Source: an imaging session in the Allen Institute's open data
# A motor cortex neuron that falls quiet when the mouse licks too soon

For 37 minutes, one neuron in a mouse's motor cortex controlled a water spout. When the neuron burst, the spout stepped closer. Mice usually learn such an arrangement within minutes. This one earned water on only 43 of 201 trials, and the neuron was no more active at the end than at the start.

The neuron had an awkward place in its circuit. It tended to be active when its neighbours were quiet. Each step it produced set those neighbours off. Once the spout came near and the mouse began to lick at it, still dry, the neuron fell almost silent and the spout stalled. When water did arrive, the strongest lasting response came three seconds later, from four cells that switched on as the spout was taken away.

## The circuit and the task

Layer 2/3 of motor cortex lies between sensation and action. In the whisker region, where it has been mapped closely, it sends the strongest local projection down to the output cells of layer 5 (Hooks and colleagues, PLoS Biology, 2011). Inputs from somatosensory cortex and thalamus reach both its excitatory cells and its inhibitory interneurons, so a sensory event brings both excitation and inhibition (Goz and Hooks, eNeuro, 2023).

Twenty hand-picked cells were followed here, 125 µm deep in the primary motor cortex of a five-month-old female. Her cortical neurons, presumably mostly excitatory ones, carried the red calcium indicator jRGECO1a. She had also been injected to label noradrenergic axons, but 18 of the 20 outlines were the size of cell bodies, and I treat the signals as cortical. Activity is given as fluorescence above each cell's own baseline, in percent, and changes are in percentage points.

Each trial began with the spout withdrawing and a sound cue. Whenever the chosen cell, the conditioned neuron, brightened past a fixed threshold, it drove the spout forward in steps of 0.7 mm. Nine steps within ten seconds, followed by a lick, released water. In the published version of this task, the conditioned neuron roughly doubles its activity within 40 trials (Daie and colleagues, bioRxiv, 2026). How much training this mouse had already had is not recorded in the session.

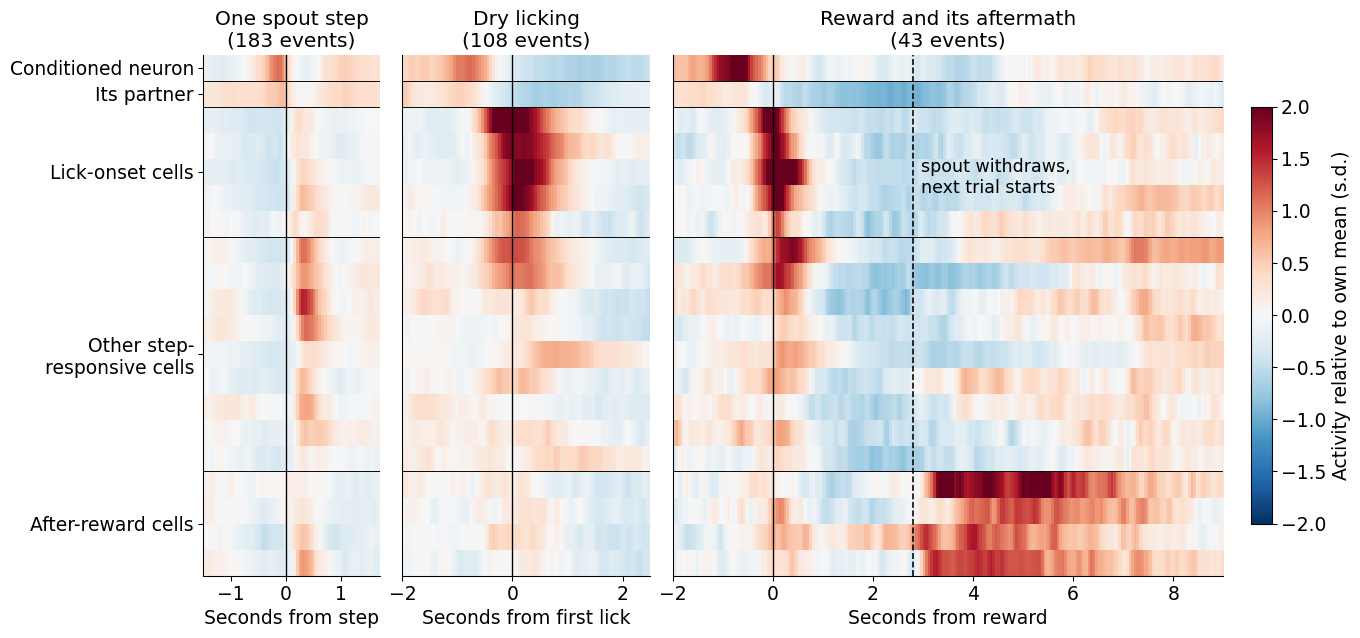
Each row above is one cell, averaged around three kinds of event. Red is more active than usual and blue is less. On a rewarded trial, activity passes from the conditioned neuron to a group that marks the start of licking, subsides during drinking, and reappears in the bottom four cells.

## 1. The conditioned neuron runs against its neighbours

Most of these cells rose and fell loosely together. The average correlation between two cells was 0.14, some of it perhaps shared background glow, and the strongest shared pattern accounted for 23% of their variance. Only two cells ran against the population: the conditioned neuron and one other, which I call its partner. The two correlated with each other at 0.21.

The opposition persisted during 7.6 minutes of lulls, away from steps, licks, trial starts and rewards. There the conditioned neuron correlated with the main group at −0.13. That is weak, just beyond what time-shifted traces produced, and about a quarter of it went with brain movement. Its bursts sat in troughs of its neighbours' activity, whether or not the spout then moved. The same order appeared when a trial began after a miss. Twelve neighbours responded within about half a second, and the conditioned neuron rose, by 15 points, only as they subsided about a second in.

The lulls also preserved much of the circuit's organisation. Pairs that were correlated around task events tended to be correlated between them (r = 0.75 across pairs). The dominant pattern in the lulls resembled the response to a spout step (r = 0.85 across cells, or 0.68 without the two contrary cells).

A plausible mechanism is that a shared input excites the majority and, through interneurons, holds down a minority. Alternatively, the two sets may prefer different movements or postures. No video accompanies the recording, and the lulls need not have been rest.

## 2. One neuron's burst comes back to the circuit through the spout

A single step of 0.7 mm was a strong stimulus. After 183 isolated steps, with no tongue contact nearby, 17 of the 19 other cells brightened, by 20 points on average and by up to 48. A typical response was half grown about 0.17 seconds after the step and peaked at about 0.3 seconds. The group responded to 95% of these steps, and as strongly in the last third of the session as in the first. Some of the rise was recovery from the preceding trough, but 14 cells also exceeded their level from before it.

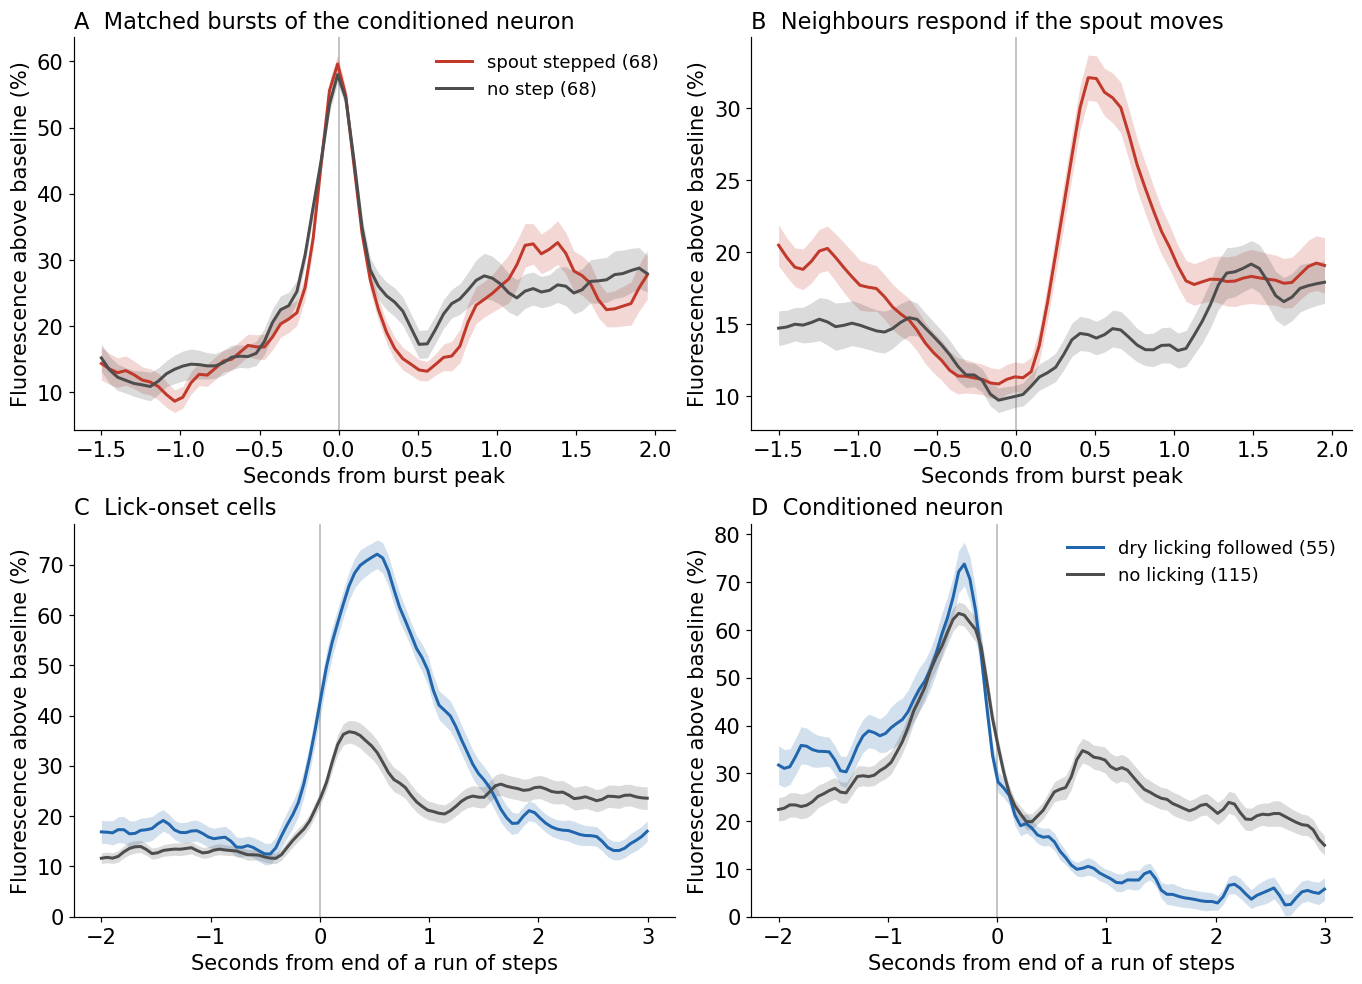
Since every step follows a burst of the conditioned neuron, that neuron might simply be exciting its neighbours. Bursts near threshold offer a test, because some moved the spout and others did not. In 68 pairs of bursts matched for size (panel A), the neighbours rose by 18 points when the spout stepped and by 3 when it stayed still (panel B). The difference held in both halves of the session. Most of the neuron's apparent influence on its neighbours therefore travelled through the apparatus.

The likely route is the touch, sound or vibration of the moving spout, which in the published task carries a pole for the whiskers to feel. A quick movement in reply, including a lick that fell short, could also contribute. The withdrawal and cue at the start of a trial recruited a similar pattern of cells (r = 0.75), which suggests a fairly general response to something happening at the spout. Brain movement, sampled once a second, accounted for almost none of it. Background glow from surrounding fibres could inflate the count of responding cells, although it would not readily explain responses that differed sevenfold in size, or a partner cell that dimmed.

## 3. Five cells mark the launch of licking

The mouse did not wait for the spout to finish its journey. On failed trials she touched it with her tongue in all 49 cases where it had made seven or eight steps. She touched it in none of the 37 where it had made three or fewer, but it was then probably out of reach, and licks at empty air went unrecorded. There were 108 bouts of dry licking at the spout, and 94% began within 1.5 seconds of a step, against about 50% expected by chance with the spout in reach.

Nine cells brightened at the start of these bouts. Five of them, a group with no sharp boundary, rose by 46 points on average and were half activated 0.25 to 0.45 seconds before the tongue first made contact. They responded to steps too, but their response depended on what the mouse did next. With the spout already near, one or two steps raised them by 47 points if licking followed and by 20 if it did not. The other twelve step-responsive cells together showed no such preference (13 against 12 points), although two leaned the same way.

The group burst before dry and rewarded bouts alike, then faded within about a second even when licking continued. Its members correlated at 0.38 overall but only 0.12 in the lulls, so a shared event does most to bind them. They probably take part in launching a reach of the tongue, or the change of posture that goes with it. Their lead is measured from contact, and the movement itself must begin earlier. The brain shifted by about a micrometre at these moments, but the response was nearly as large when it stayed still.

## 4. The neuron that would bring the water falls quiet during dry licking

While the mouse licked the dry spout, the conditioned neuron averaged 9% above baseline, against 23% during the rest of the time allowed for the task. It was above threshold 1% of the time instead of 7%. The spout slowed fivefold, from 0.74 to 0.14 steps per second. Dry licking took up 14% of the available time and occurred on 80 of the 156 trials in which the spout fell short.

This was more than a pause after a burst. Following a run of steps without licking, the neuron rebounded to 25% within one to two seconds. When the run recruited the lick-onset cells and licking followed, it sank to 6% (panels C and D above). Runs that led to licking were longer and ended nearer the mouse, but a gap of 12 points remained after allowing for that. The silence was just as deep when the brain was still, and it appeared in every third of the session.

Successful trials mostly outran the problem. A median of five steps came in the final second, and only 10 of the 45 completed approaches included dry licking before their last half second.

Two results limit this reading. First, licking as such does not silence the neuron: during real drinking it held an ordinary level of 19%, although its partner was suppressed in both cases. Second, the cost in rewards is unproven. Among trials that paused after reaching the fifth step, 17% were completed if the mouse licked promptly and 24% if she did not, a difference well within chance.

My guess is that the effort of reaching for a distant spout engages a motor pattern that inhibits this cell. If so, the task set the animal's natural response to approaching water against the activity needed to obtain it. The cell might instead accompany a posture that such reaching interrupts. It once averaged about 110% for eight seconds, with its neighbours quiet, while the mouse left the fully advanced spout untouched.

## 5. Drinking quiets most of the circuit

Drinking was the most vigorous licking of the session, at seven licks per second, yet most cells were unusually quiet during it. From 1.3 to 2.3 seconds after the water arrived, 13 of the 20 were reliably below their session average and only one was above it. The 13 fell to 5% above baseline, from an average of 18%. They were quieter than in the lulls (14%) or at the same stage of long dry bouts (also 14%). Against the stricter reference of the seconds before each approach was completed, seven cells were reliably suppressed.

These cells thus seem more concerned with detecting the spout and starting an action than with sustaining it. Rhythmic licking is known to be patterned in the brainstem, and they may lose their drive once that rhythm takes over. Brain movement predicted less than a tenth of the drop. A fall in background fluorescence could contribute to so widespread a change.

## 6. Four cells switch on when a rewarding spout is taken away

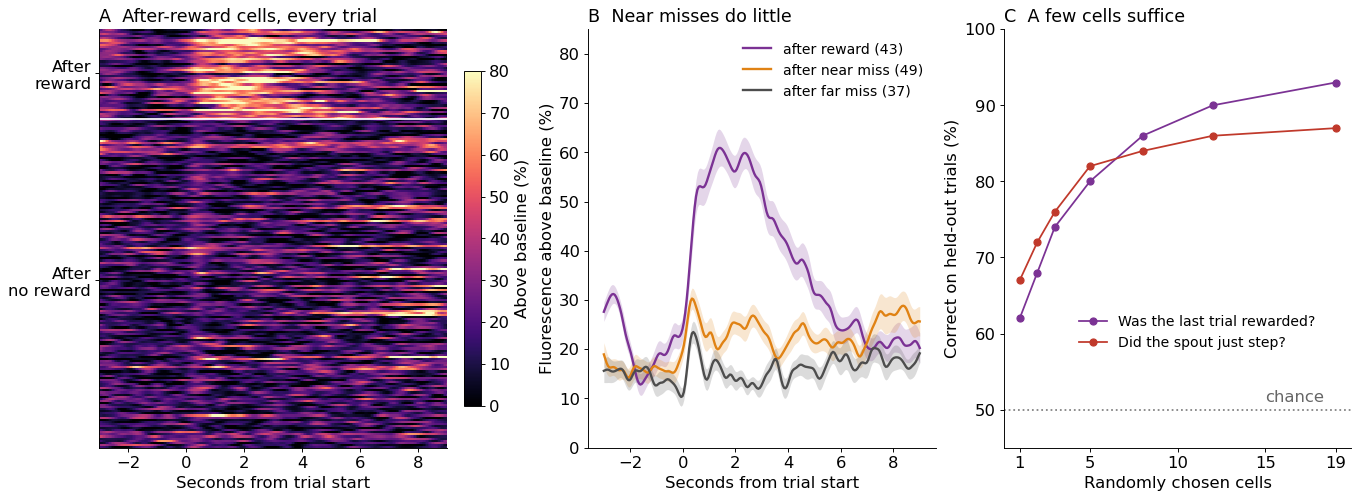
About 2.8 seconds after each reward the spout withdrew for the next trial. This cut the drinking short: on 22 of 43 occasions the tongue was still touching the spout as it left. Four cells then became strongly active and stayed so from about 0.5 to 4 seconds into that trial. Between the first and fourth seconds they averaged 54% above baseline, compared with 17% after unrewarded trials. On 38 of 43 occasions they exceeded a level reached after only one unrewarded trial in twenty (panel A). The same four stood out in odd and even rewards taken separately, and the response did not weaken over the session. Only one of them had been active during the drinking itself. The strongest was a profile about 4 µm across, possibly a dendrite.

Withdrawal alone does not explain this. After near misses, when the spout retreated almost as far, the four reached only 23% (panel B). After misses that ended with the mouse licking they were similarly low. On the two trials where the spout came all the way and she never collected the water, they stayed at 12%. The response was undiminished when the brain was still.

A fifth cell carried a slower trace, with twice its usual activity from 3 to 8 seconds into the next trial. The conditioned neuron went the other way. Its usual rise a second into the trial was missing (8% against 27%), and the first step came at a median of 3.2 seconds instead of 1.9. Success was no more likely after a reward (14% against 23%, not a reliable difference).

Daie and colleagues also describe activity that outlasts reward and changes when drinking stops. The cells here could hold a memory of the outcome, or signal that a good source has been lost. They could equally mark the end of rhythmic drinking, or accompany swallowing, grooming or licking at empty air, which the spout cannot detect. Because withdrawal followed reward at an almost fixed delay, a response to the withdrawal cannot be separated from a delayed response to the water.

Whatever its origin, the signal is easy to read (panel C). On held-out trials, with chance at 50%, five random neighbours revealed whether the previous trial had been rewarded with 80% accuracy. All 19 gave 93%, and the four after-reward cells alone gave 90%. The information lasted about seven seconds into the new trial. News of a spout step was more evenly spread: one random cell gave 67%, five gave 82% and all 19 gave 87%. Activity just before a trial did not reliably predict whether that trial would succeed (52%).

## 7. Success rose and collapsed while the neuron stayed the same

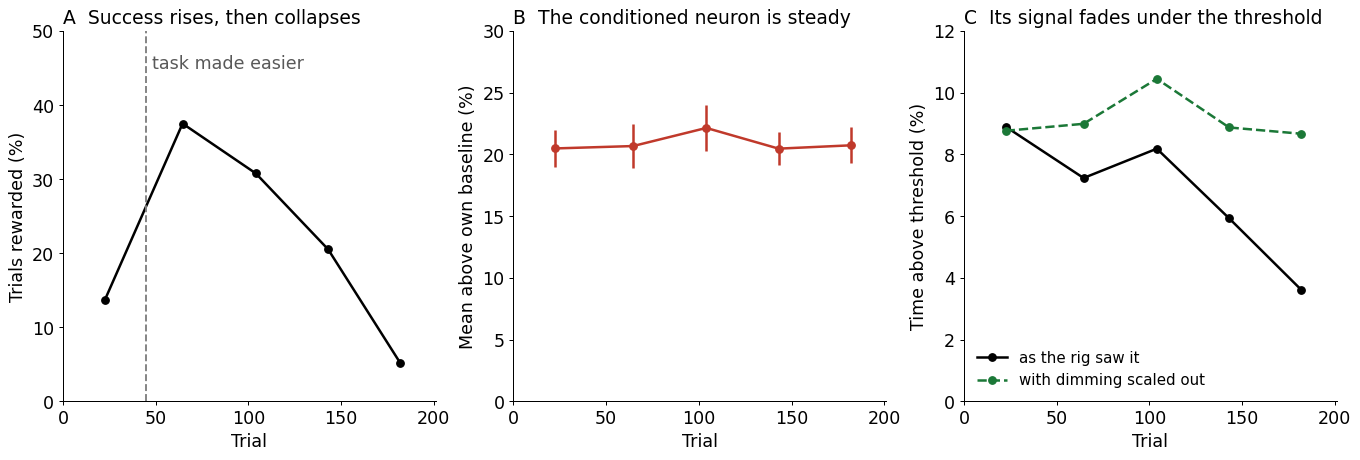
The mouse's record looks like learning followed by giving up. She succeeded on 14% of the first 44 trials, 38% of the next 40, and 5% of the last 39. Yet the conditioned neuron's mean activity stayed between 20% and 22% above baseline in all five blocks of the session.

The rise coincided with the experimenter doubling the gain between activity and spout speed, which earned a sizeable burst about 40% more steps. The fall coincided with a slow dimming of all 20 cells, by 6% to 24%, probably from bleaching, since the focus held steady. The conditioned neuron's baseline dropped 11% between the first and last blocks while the threshold stayed fixed. A burst had to reach 65% above baseline to count at first, and 85% by the end. Time above threshold fell from 8.9% to 3.6%.

With the dimming scaled out, the last block would have had 8.7%, essentially the starting value. If the dimming is instead treated as a loss of background light, about half the decline is recovered. Waning engagement may have contributed, since the neighbours were slightly less active at the end. But the mouse still licked on all eight late trials in which the spout made at least seven steps.

## What this session suggests

These are 20 selected cells in one mouse on one day, and the links between them are correlations. Within those limits, the session shows that a neuron wired to a machine keeps its ties to the animal's other behaviour. This one was active in its neighbours' pauses, went quiet during premature licking, and was slow to restart after a reward.

Why it did not learn is a guess. The threshold was demanding: the published protocol places it at a cell's median resting fluorescence, whereas this cell exceeded it only 7% of the time. Rewards came about once a minute. And the event closest in time to each reward was the burst of the lick-onset cells, while the conditioned neuron had peaked some 0.7 seconds earlier. A learning rule that strengthens whatever was most recently active might favour the reach, the very action during which this neuron falls quiet, although the published task also ends in a lick and mice do learn it.

